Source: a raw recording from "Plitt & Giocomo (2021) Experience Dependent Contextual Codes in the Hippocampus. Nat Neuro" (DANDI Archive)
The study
Head-fixed mice run virtual linear tracks whose appearance can be blended between two extremes (morph 0 and 1), during two-photon imaging of hippocampal CA1 through an implanted cannula. The authors compare mice with different prior experience of the blends.

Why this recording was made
It is one of many sessions collected to relate CA1 activity to position, track appearance and training; this excerpt was not chosen for its content. Awake male mouse R2 (CaMKII-cre hemizygous) is a 'rare morph' animal, trained largely on the extremes. Excitatory neurons of the pyramidal layer express GCaMP6f (brighter when calcium rises). Left: fluorescence. Right: same field, rise above each pixel's clip median divided by local noise; bright spots are active cells, fine speckle is noise. The clip lasts 44.95 s: 140 frames, about 0.32 s apart, each averaging five raw frames, with further smoothing over neighbouring frames, 2x2 binning and rigid alignment. Brief events are blurred, and steady brightness is removed on the right. Laps: 72 (morph 0.75) until 1.3 s; 73 (morph 1) 2.8-16.6 s; 74 (morph 1) 18.3-32.2 s; 75 (morph 0.5) from 42.9 s. Reward at 10.1 s; lick bouts 5.2-14.0 and 21.0-29.6 s. Scale not recorded.

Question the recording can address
Which cells change fluorescence, when, and is there any relation to position, track, running, licking or reward?

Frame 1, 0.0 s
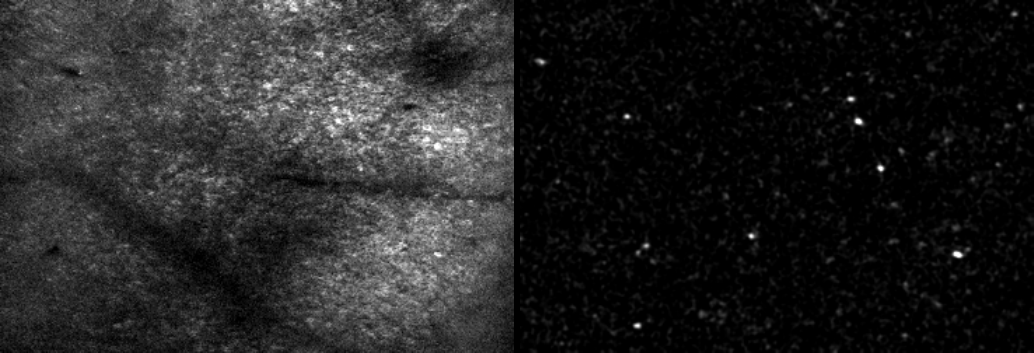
The pyramidal cells of hippocampal CA1 are firing sparsely as the mouse nears the end of lap 72 on the morph 0.75 track. Their densely packed cell bodies make the grainy GCaMP6f texture, and the dark branching bands are probably blood vessels, which absorb light and carry no indicator. When a pyramidal cell fires, particularly in a burst, calcium enters through voltage-gated channels and GCaMP6f brightens, then dims over several hundred milliseconds as calcium is cleared, so each signal trails the spikes.

Only eight or so compact, soma-sized spots rise clearly above their own baseline, among many hundreds of probable cells that stay quiet. In other work, inhibition from local interneurons helps keep CA1 this selective, and many of its cells are place cells, each firing in a limited stretch of track and often changing its field when the surroundings change. The active cells lie scattered, three of them loosely grouped, which fits the weak anatomical ordering of place fields known in CA1.

These could be cells with fields near the track's end, but one moment cannot separate position from running or chance firing. Laps 73 and 74, both morph 1, offer the test: do the same cells return at matching points, with reward delivered only on the first?

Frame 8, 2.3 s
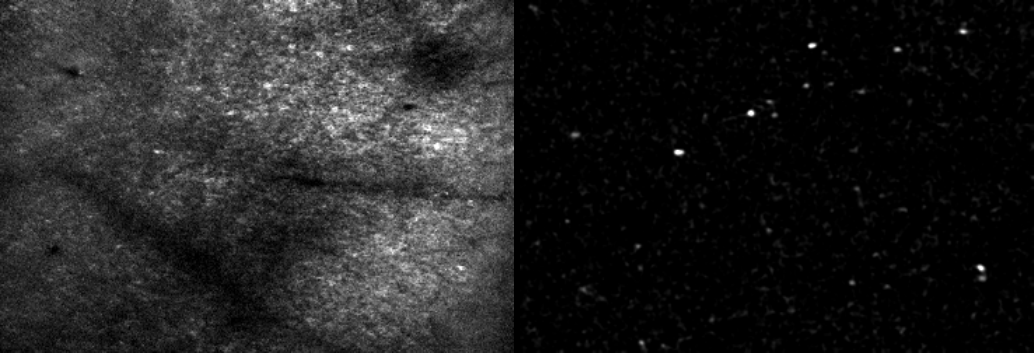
CA1 has exchanged one small active set of pyramidal cells for another as lap 72 ends and the mouse passes into the gap before lap 73. The brightest of the earlier cells, toward the lower right, grows until 0.6 s, is weaker at 1.3 s and nearly dark by 1.6 s. The loose trio has also nearly gone by 1.3 s. This probably reflects firing that stopped while calcium was pumped out over the following second. One upper cell joins late, bright from 1.0 s, strongest at 1.3 s just as the lap ends, and dark by 1.9 s. That is the pattern of a field at the very end of the track.

Activity looks thinnest near 1.6 s. By 1.9 s other cells begin to rise, and by 2.3 s several are bright, including a close pair at the lower right, distinct from the earlier cell there. The vessels stay in place, so tissue shift is an unlikely cause.

Leaving end-of-track fields for the new surroundings would explain this handover. The mouse ran at about 74 cm/s over the first two seconds, so reactivation during a pause fits poorly.

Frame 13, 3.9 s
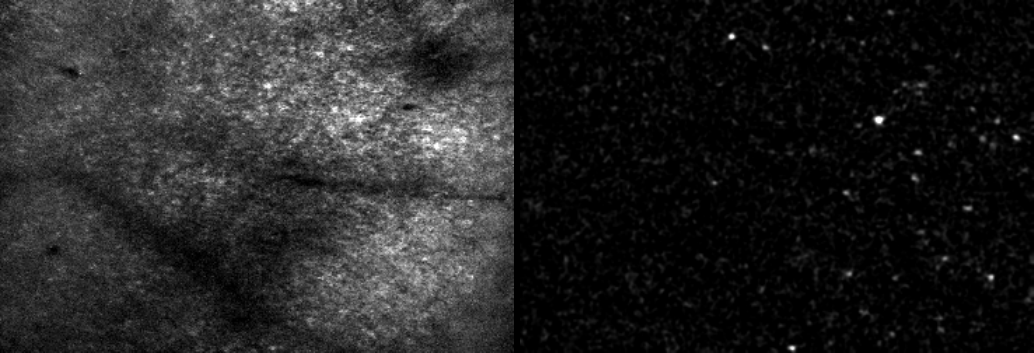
CA1 pyramidal cells are handing activity from one small group to the next as the mouse enters lap 73 at 2.8 s, running at about 86 cm/s. Most cells bright at 2.3 s fade first, though one upper cell lasts until 2.9 s. Two neighbours near it brighten from 2.6 s, peak at 2.9 s and are gone by 3.6 s. A cell farther right is strongest at 3.2 and 3.6 s, then dims just as another above it flares at 3.9 s, about 90 cm into the track.

This staggering fits place cells firing in turn as the mouse runs through successive fields, each signal stretched by calcium clearance and frame smoothing. Hippocampal replay usually lasts a few hundred milliseconds or less and occurs mostly when the animal is still, so it would not explain a relay of over a second at full running speed. Running-related or chance firing remains possible.

The start of lap 74, also morph 1, will show whether these cells return in this order.

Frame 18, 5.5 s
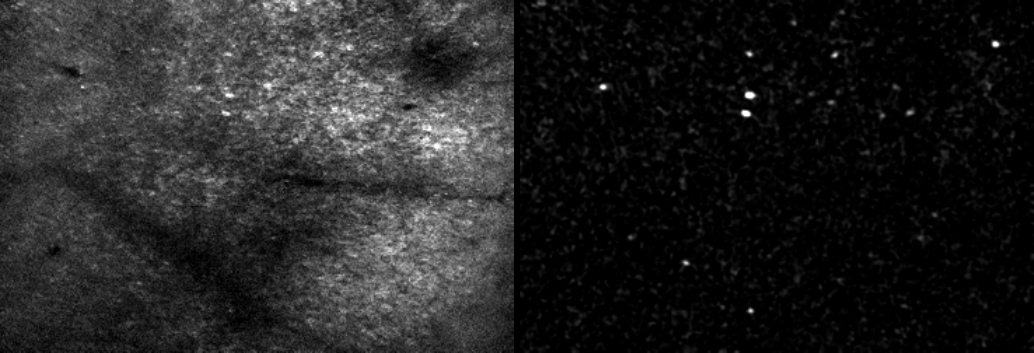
CA1 continues its relay along lap 73, with a new group of pyramidal cells taking over at about the time licking starts at 5.2 s. The cell that flared at 3.9 s peaks at 4.2 s, weakens by 4.9 s and is almost dark by 5.2 s. A cell below it is active only around 4.5-4.9 s. Two close neighbours then brighten one after the other, the upper from 4.9 s and the lower from 5.2 s, and both are strong enough at 5.5 s to show in the plain fluorescence. Their staggered onsets suggest two separate cells, perhaps with overlapping fields. Cells elsewhere join at 5.2 and 5.5 s.

The upper neighbour's rise slightly precedes the licks, and calcium lags spiking, which argues against licking as its trigger, though frame smoothing blurs onsets. This licking comes well before reward, so it is probably anticipatory and tied to position itself. Since lap 74's licking begins at a similar delay, a match there would not by itself separate place from licking.

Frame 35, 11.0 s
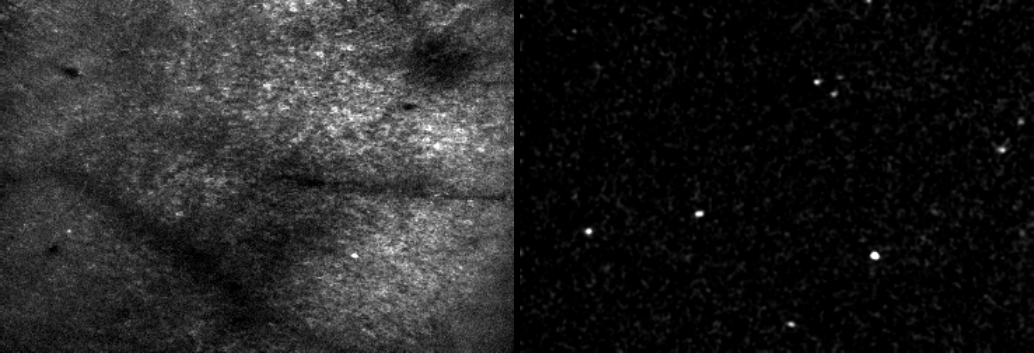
CA1 keeps turning over its active pyramidal cells throughout one continuous lick bout, so licking alone cannot explain which cells fire. Of the close pair bright at 5.5 s, the upper cell is dark by 6.5 s, while the lower is still strong then and gone by 7.4 s. An upper cell is weak at 6.5 s, dominates at 7.4 s and is dark by 8.4 s. Several others share the activity around 8.4-9.1 s. This fits successive place fields, crossed ever more slowly: speed falls from about 34 to 17 cm/s, and the mouse is stationary near 345 cm from about 10 s.

Reward at 10.1 s brings no visible population-wide flash. One left-hand cell is silent at 9.1 s but already strong at 10.0 s, so its firing probably began before delivery, and it remains active at 11.0 s. After reward a few cells do brighten together, including a close upper trio that flashes at 10.3-10.7 s and is fading by 11.0 s. In other work, awake replay occurs just after arrival at a reward site (PMC5697915), so brief reactivation is possible. The brightest cell at 11.0 s, farther right, appears only after reward. It could respond to reward or represent that location; unrewarded lap 74 can help separate these possibilities.

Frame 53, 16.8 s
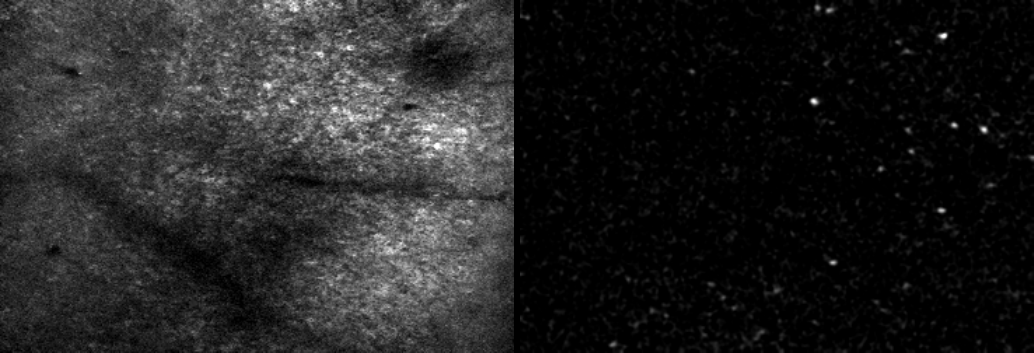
CA1 pyramidal cells fall nearly silent after reward, then resume their relay as lap 73 ends. The bright cell that appeared after reward and the left-hand cell are both dark by 12.0 s, when one lower-right cell is the only strong signal. By 12.6 s none stands out, although the vessels hold their position. Licking continues until 14.0 s, so licking alone does not sustain activity, and the post-reward cell does not fire throughout consumption.

The mouse has stopped, averaging 0 and then 5 cm/s between 10 and 14 s, so the silence coincides with immobility. In adult hippocampus, principal cells usually fire more as the animal moves (PMC9363116). Brief replay could still be missed.

Several cells return by 13.3-13.9 s, before licking ends, and more are bright at 15.8 s as the mouse runs at over 40 cm/s. One right-hand cell, dim at 14.9 s, peaks at 15.5 s and is dark by 16.8 s. Several cells from the end of lap 72 fire again at matching places: two near 410 cm, and the upper cell from that lap's last moment peaks at 16.5 s, again close to 445-450 cm. That is how end-of-track place cells should behave, and the two tracks, morph 0.75 and 1, share at least part of this code.

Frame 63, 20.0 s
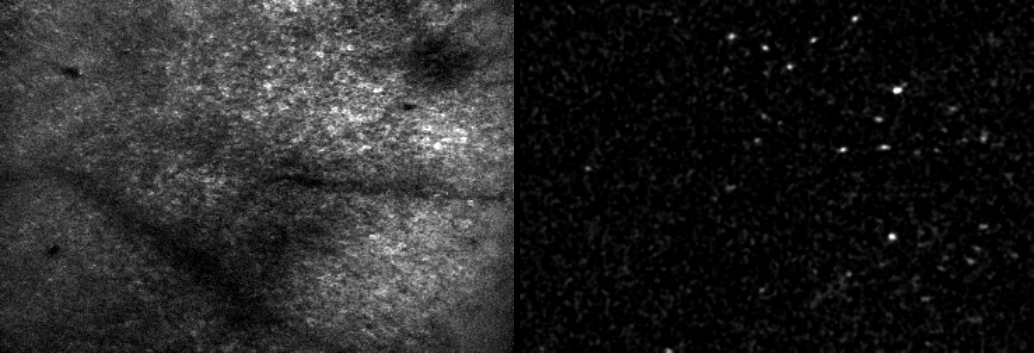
CA1 pyramidal cells pass activity through a separate between-lap group, then replay lap 73's opening sequence as lap 74 begins. The end-of-lap cells dim by 17.5 s and have faded by 17.8 s. Several lower-left cells are bright at both times but dark by 18.4 s, just after lap 74 begins. CA1 therefore stays active in the gap, although signals at the very edge could be tissue movement. These cells may represent the inter-lap context.

From 18.8 s the early cells of lap 73 fire again, in nearly the same order. The right-hand cell that led lap 73 at 3.2 s leads here too, 0.5 s into the lap in place of 0.4 s. A far-right cell and one at the bottom edge follow at 19.1 s, then an upper cell and the strong right-hand cell of 3.9-4.2 s, both peaking at 19.7 s. Their firing positions on the two laps differ by at most a few tens of centimetres, within about 40-120 cm of the start.

This is strong evidence for place cells on a repeated track. Elapsed time still runs almost in step with position, because the mouse sprints at about 85 cm/s at the start of both laps. Not every cell repeats: a right-hand cell strong at 20.0 s was only weak on lap 73.

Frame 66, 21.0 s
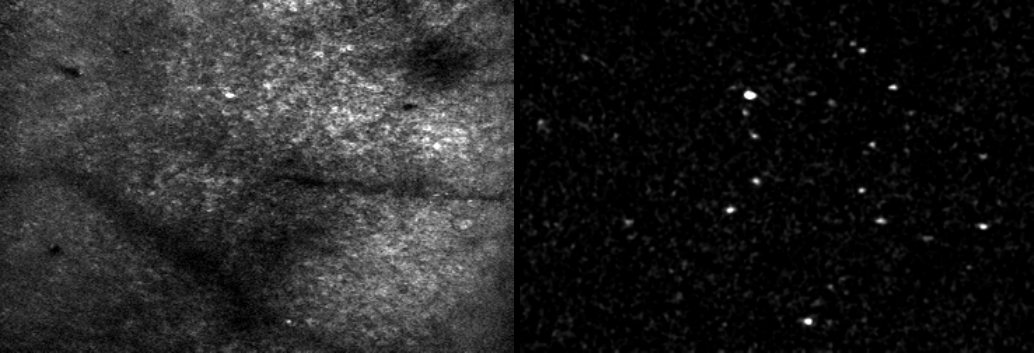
CA1 pyramidal cells replace most of their active set again as lap 74 reaches its lick onset at 21.0 s, and the dominant cell is one already seen at this stage of lap 73. The strong lower-right cell of 20.0 s fades by 20.4 s and is gone by 20.7 s, while a neighbour just above it rises, peaks at 20.7 s and dims. An upper-left cell, unremarkable at 20.4 s, is strong at 20.7 s and dominant at 21.0 s, when it and a lower cell that began rising at 20.7 s both stand out in plain fluorescence.

This upper-left cell is the upper member of the close pair that was bright on lap 73. It peaked at about 180 cm then and at about 208 cm now. Its partner below is only faint this time, and two right-hand cells from lap 73 also return near 20.7 s, so the sequence repeats with variable strength. Such variation from lap to lap is usual for place cells.

The rise again precedes licking, making licking an unlikely trigger, though smoothing blurs the margin. Lick onset follows at a similar place on both laps, so anticipation of reward could still contribute.

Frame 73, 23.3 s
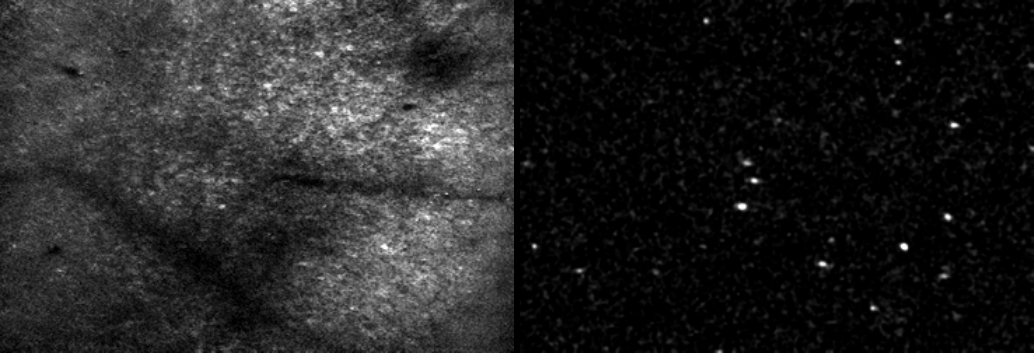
CA1 pyramidal cells keep exchanging activity after licking begins, again showing that a single licking-driven group does not account for the relay. The dominant upper-left cell of 21.0 s shrinks by 21.7 s and is nearly gone at 22.0 s. Below it, a central cell already faint at 21.0 s is strong from 21.3 to 22.0 s, then declines slowly and is still visible at 23.3 s. The same cell fired on lap 73 at 6.5 s, and its peaks on the two laps fall near 253 and 247 cm. Two seconds outlasts the usual decay of GCaMP6f after a brief burst, so it probably fired repeatedly as the mouse slowed from about 50 to 30 cm/s.

A neighbour to its left appears abruptly at 21.3 s and is nearly dark by 22.6 s, when a lower-right cell becomes bright. Another cell close to the central one emerges at 23.3 s. The left-hand cell was not active at this place on lap 73, and its rise just after lick onset leaves a lick response open.

The upper cell that dominated lap 73 at 7.4 s stays silent here. The sequence is therefore reproduced by some cells and dropped by others, as expected of place cells that do not fire on every pass.

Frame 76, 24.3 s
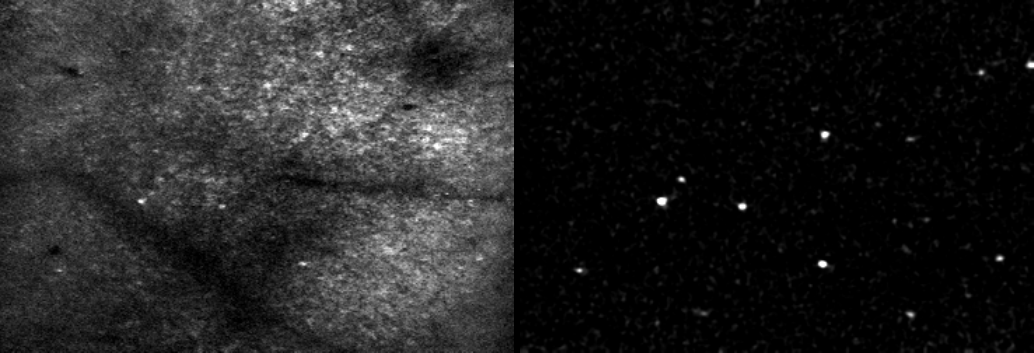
CA1 pyramidal cells advance the relay in two overlapping steps while the mouse keeps licking. The long-lasting central cell, with the dim cell above it, finally fades by 23.9 s. The neighbour just below it, new at 23.3 s, peaks at 23.6 s and weakens by 24.3 s. A cell farther down follows a similar course. Before either has gone dark, two close left-hand cells and one upper cell, all faint at 23.6 s, become strong at 23.9 s. The lower of the left pair is still growing at 24.3 s, when it stands out in plain fluorescence.

Three of these cells also fired on lap 73 in the same stretch. The neighbour below the central cell peaked there at 8.1 s and here at 23.6 s, near 310-320 cm on both laps. The upper cell and the lower left-hand cell fired there at 7.8 and 9.1 s, within about 40 cm of where they fire now, although both are stronger this time. That supports partly overlapping place fields, with calcium clearance stretching each signal.

The mouse has slowed to about 14 cm/s near 335 cm, close to where reward came on lap 73. Onsets some 3 s into the lick bout argue against lick onset as the trigger, but anticipation building toward the reward site remains possible.

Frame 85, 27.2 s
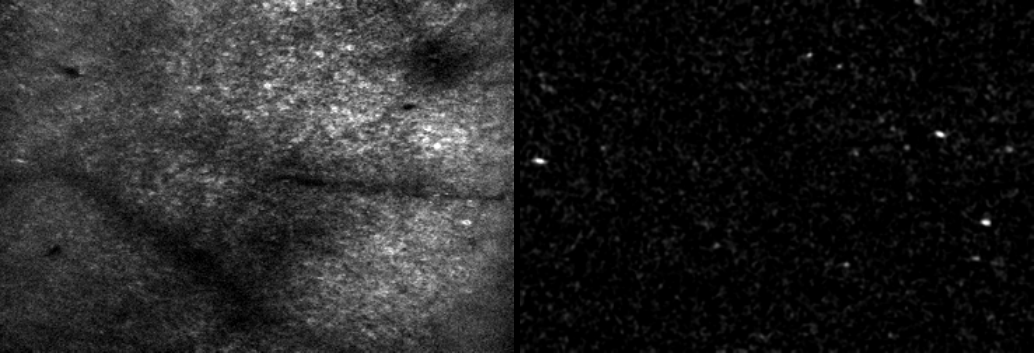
CA1 pyramidal cells fall into another near-silence as the mouse creeps past the earlier reward site, and then recruit a new set, all while licking continues and without reward. The upper, central and lower-right cells of 24.3 s are weak or gone by 25.2 s. Two others, one beside the strong left-hand cell and one well below it, are bright at 25.2 s but fade by 25.9 s. The left-hand cell outlasts them, shrinking from 25.2 s to a faint trace at 26.5 s, so it probably fired repeatedly while the mouse moved slowly through its field.

The cell beside it is the left-hand cell that was active around lap 73's reward. It fires here near 354 cm, against 346 cm then, so it needs no reward and fits a place or reward-expectation field. Lap 73's bright post-reward cell behaves differently. It stays dark as the mouse passes 345-355 cm, and throughout this interval. That fits a reward response, but firing tied to standing still is also possible, because the mouse does not stop fully here.

Lap 73's lull followed reward, but this one shows that reward is not required. Speed has dropped to about 8 cm/s, so reduced place-cell firing during slow movement is the likeliest shared cause. By 27.2 s a far-left cell and two right-hand cells are active, so the pause is brief.

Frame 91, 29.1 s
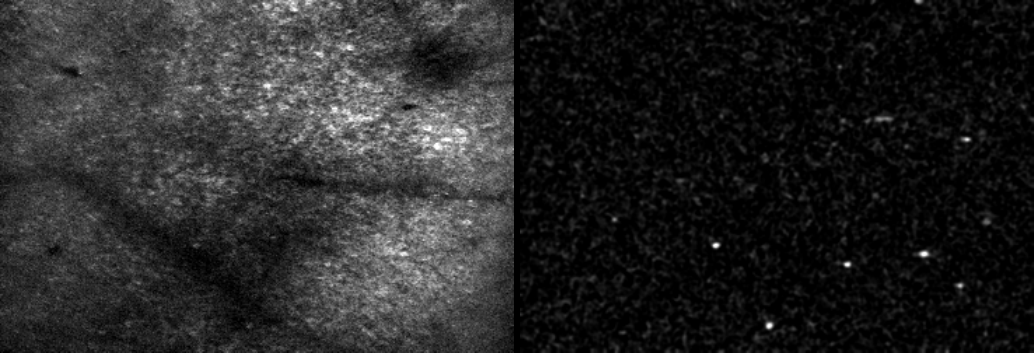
CA1 pyramidal cells rebuild activity gradually after the lull, while the mouse is still licking. The far-left cell stays strong until 27.5 s and is gone by 28.1 s. The upper right-hand cell lasts until 28.1 s and is dark by 28.8 s, as a neighbour just beside it rises. A lower central cell, faint at 27.2 s, is clear by 27.8 s and remains bright through 29.1 s. Three more below join from 28.5 s.

Signals lasting over a second while recruits accumulate suggest repeated firing in fields crossed slowly. The mouse covers only about 16 cm between 28 and 30 s, at roughly 11 cm/s. The recruitment precedes lick offset at 29.6 s, so stopping licking did not trigger it.

These cells were not active when lap 73 ran through the same stretch, near 370-400 cm, at over 40 cm/s and with licking finished. Firing here therefore depends on more than place, and probably also on slow movement, licking or the missing reward. Lap 73 stopped for several seconds and then ran on, whereas this lap never stops but creeps, which is why both take almost the same time.

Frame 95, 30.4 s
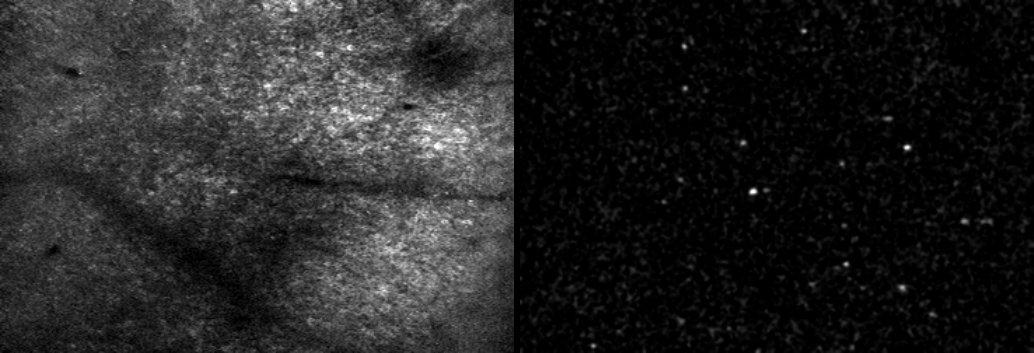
CA1 pyramidal cells hand activity to a new group across the end of licking at 29.6 s, with no visible population-wide switch at that moment. The lower central cell and the one near the bottom are already weaker at 29.4 s and almost gone by 29.8 s. A third lower cell persists to 30.1 s before dimming, so their decays are staggered. In the upper right, one cell faint at 29.1 s is clear by 29.4 s and strongest at 29.8-30.1 s, while a neighbour just above it brightens and fades sooner. A central cell emerges at 30.1 s and dominates at 30.4 s, with several dim recruits above it.

The upper-right rise begins before licking stops, although smoothing blurs that margin. The central cell's later onset could fit either a place field or the mouse speeding up, from about 11 cm/s before 30 s to 34 cm/s after it. Licking stopped about 2.6 s before the end of both laps, but at different places, near 345 cm on lap 73 and near 397 cm here. The cells seen at this lick offset are also not those seen at lap 73's, so lick offset itself does not call up a fixed group.

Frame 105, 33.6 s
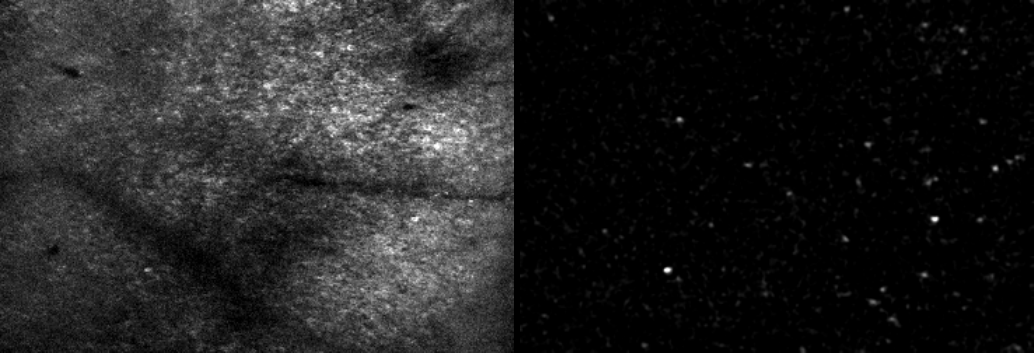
CA1 pyramidal cells complete their end-of-lap relay and switch to a different set as lap 74 ends at 32.2 s. The central cell of 30.4 s is dark by 31.0 s, while a right-hand cell, faint at 30.4 s, becomes strong at 31.0-31.4 s, dims by 32.0 s and is gone by 32.7 s. It was not active at the end of lap 73, so it does not repeat.

An upper cell that flares briefly at 32.0 s does repeat. The same cell peaked just as laps 72 and 73 ended, each time within about 10 cm of the end of the track. It does so whether the lap was rewarded (73) or not (74), and on morph 0.75 as well as morph 1, which makes it the clearest end-of-track place cell here.

A lower-left cell, already faint at 32.0 s, dominates at 32.7-33.0 s and shrinks by 33.6 s, as several dim lower-right cells fade and a new right-hand cell appears. This lower-left cell also fired in the previous gap, at 17.1-18.1 s, along with a few of the dimmer ones. That repetition fits coding of the lap's end or the start of the gap. The gap lasts until 42.9 s, so it can test whether turnover continues off the track.

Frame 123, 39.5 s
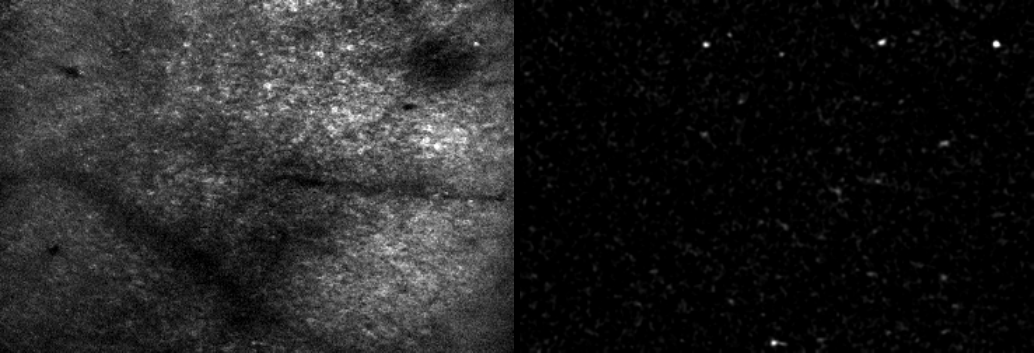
CA1 pyramidal cells stay active well into the gap after lap 74 and then fall quiet, so turnover does not need the track itself. Both strong cells of 33.6 s are dark by 34.6 s, when a scattered new set is bright. Two lower-right cells in it persist to 37.5 s, dimming gradually, which suggests repeated firing. Meanwhile, upper-central cells exchange quickly around them.

By 38.5 s almost none stand out. This lull comes with neither licking nor reward, and not with a pause either: the mouse runs at about 65-77 cm/s throughout. It therefore differs from the two lulls on the track, where the mouse stopped or crept. An unchanging between-lap scene, or firing tied to elapsed time or distance, could thin activity in this way. In a related virtual task, CA1 sequences extend sparsely into the period between laps (PMC12229899).

One cell near the top is bright at 35.6 and 36.5 s, almost undetectable at 37.5 s, then back at 38.5 and 39.5 s, with the mouse still off the track. That return is hard to explain by a single pass through a place field. Reactivation during rest or renewed movement does not fit either, because running never paused. By 39.5 s it shines with two other upper cells and one at the bottom, so activity is sparse, not silent.

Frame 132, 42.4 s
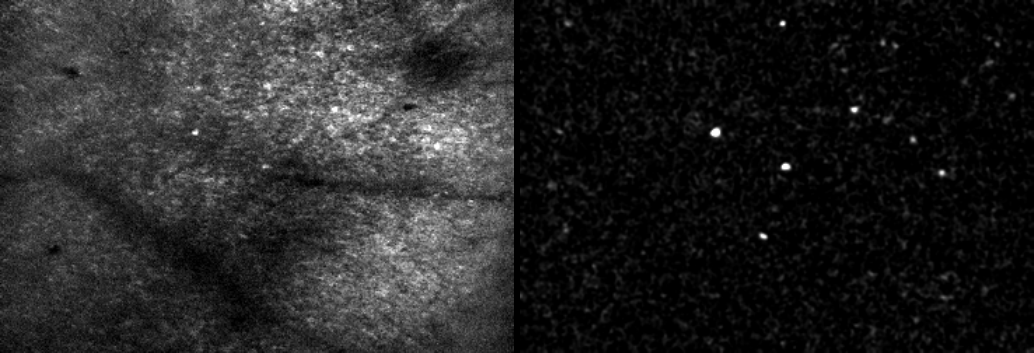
CA1 pyramidal cells fall back to weak activity and then recruit a larger set while the mouse is still running in the gap. Three of the four cells bright at 39.5 s have nearly vanished by 40.1 s, the fourth fading soon after, and only dim signals remain through 40.4 s. Two cells stand out at 40.7 s, and roughly a dozen by 41.4 s. Many of these fade quickly, while a top cell, a central cell and a right-hand cell last through 42.4 s. A left-of-centre cell, absent at 41.4 s, becomes dominant and clear in plain fluorescence.

This precedes both lap 75, at 42.9 s, and any licking, so neither the new track nor licking started it. Resumed running did not either, because speed holds near 60-70 cm/s, which also makes replay at rest unlikely.

Some cells are returning. One of the two bright at 40.7 s is a lower-right cell that was active from 34.6 s, and the top cell of 38.5-39.5 s rises a third time. The left-of-centre cell was active at 34.6 and 36.9 s. Such repeats at intervals of a few seconds suggest that CA1 partly revisits the same cells during steady running without a track. The other cell bright at 40.7 s, lower central, dims by 42.0 s and brightens again at 42.4 s, and also fits poorly with a single pass through one place field.

